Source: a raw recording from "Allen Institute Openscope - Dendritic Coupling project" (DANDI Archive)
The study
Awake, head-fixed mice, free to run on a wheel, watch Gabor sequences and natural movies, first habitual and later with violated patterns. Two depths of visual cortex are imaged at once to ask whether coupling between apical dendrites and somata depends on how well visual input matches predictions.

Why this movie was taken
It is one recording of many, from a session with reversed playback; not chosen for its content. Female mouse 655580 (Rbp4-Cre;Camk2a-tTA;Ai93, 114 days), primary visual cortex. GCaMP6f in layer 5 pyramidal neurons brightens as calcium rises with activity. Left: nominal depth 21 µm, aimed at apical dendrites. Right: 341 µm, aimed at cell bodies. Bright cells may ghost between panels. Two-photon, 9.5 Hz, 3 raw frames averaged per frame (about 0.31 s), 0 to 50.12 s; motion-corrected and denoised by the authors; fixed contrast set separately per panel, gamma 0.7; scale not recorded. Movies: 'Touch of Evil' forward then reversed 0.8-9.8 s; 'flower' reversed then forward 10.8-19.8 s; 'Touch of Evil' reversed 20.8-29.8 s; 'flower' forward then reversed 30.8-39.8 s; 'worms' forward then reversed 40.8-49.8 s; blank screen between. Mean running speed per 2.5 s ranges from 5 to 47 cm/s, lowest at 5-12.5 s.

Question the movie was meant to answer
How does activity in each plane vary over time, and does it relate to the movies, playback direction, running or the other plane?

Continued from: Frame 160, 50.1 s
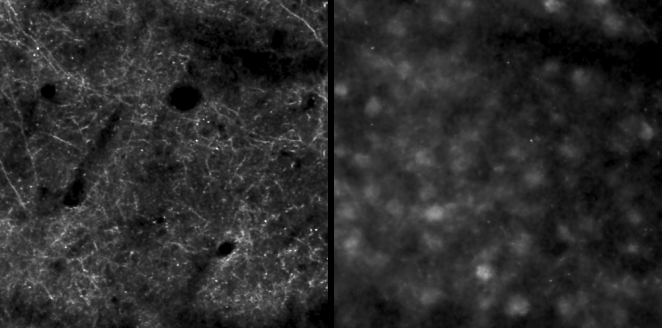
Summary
Layer 5 neurons can link input to their deep somata with input to their superficial tufts through back-propagating spikes and dendritic calcium spikes. Here, somatic firing mostly passed from cell to cell, probably as brief bursts, with calcium decaying over about a second. Broader groups were recruited at 6.6-6.9, 11.7-12.6, 13.9, 17.7-18.3 and 24.0-24.6 s, the largest about 14 cells at 18.3 s. After about 32 s, no more than five were active at once.

Tufts fired in short events that lit long stretches of branch within a frame or two, for example at 3.8, 8.5, 12.6, 17.7-18.3, 21.7, 22.7-24.6, 29.6-30.3, 35.0, 38.1, 39.1, 45.1 and 49.2 s. Most faded within a second. Several sets of branches fired repeatedly: a curved branch with scattered pieces at 8.5, 12.6, 22.7 and 40.0 s, and another set at 6.9, 13.9 and 21.7 s. By 50.1 s the tufts were quiet again, with a few somata still bright.

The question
Partly. The movie clearly shows how activity varies: staggered somatic firing, occasional group bursts and brief tuft events. The planes are related but not locked. Overall activity in the two correlated within the same frame at 0.58, above every time-shifted comparison (at most 0.39), and three somata repeatedly fired with particular branches. Yet somata also fired under quiet tufts at 12.0 and 25.5 s, in line with earlier work where about 40% of somatic events faded before the tuft (PMC6974354).

No consistent onset, offset or direction-switch response appeared; several events began before these transitions (20.5, 29.3, 34.7, 49.2 s), and average activity was similar during blanks and movies. Tuft activity showed no relation to running (rank correlation 0.02), and somatic activity tended to be lower at faster running (-0.42 over 20 bins, not conclusive). With so few repeats, movie, direction and running effects cannot be established.

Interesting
1. Three soma-branch pairs recurred: a central soma with the small-vessel branch at 29.6, 35.3, 38.1, 39.1 and 45.1 s; a second at 3.8, 31.5 and 38.1 s; a third at 37.2, 42.9 and 47.0 s. Each is probably one neuron, with moderate confidence. A soma at the central site also fired at 20.2 s with the branch dark, perhaps an overlapping neighbour or a burst that failed to reach the tuft. Tracing the dendrites through a z-stack would test this.

2. Two neighbouring somata were bright together at 12.0 and 19.2 s, near mirrored flower times if its halves are exact mirrors. They did not light together when the flower was shown again at 30.8-39.8 s, where only one fired, at 36.9 s. A scene-tuned ensemble is therefore doubtful and shared internal drive likelier; repeated, frame-aligned presentations would test it.

3. Dendrites often darkened while somata still glowed, including within the recurring pairs: at 38.1 s the second pair's dendrite halved in about 0.2 s and its soma in 0.5 s. Faster clearance in thin branches or longer somatic spiking could explain this. I am fairly sure of the difference, not its cause; paired electrical recording and calcium imaging of one identified cell would separate these.

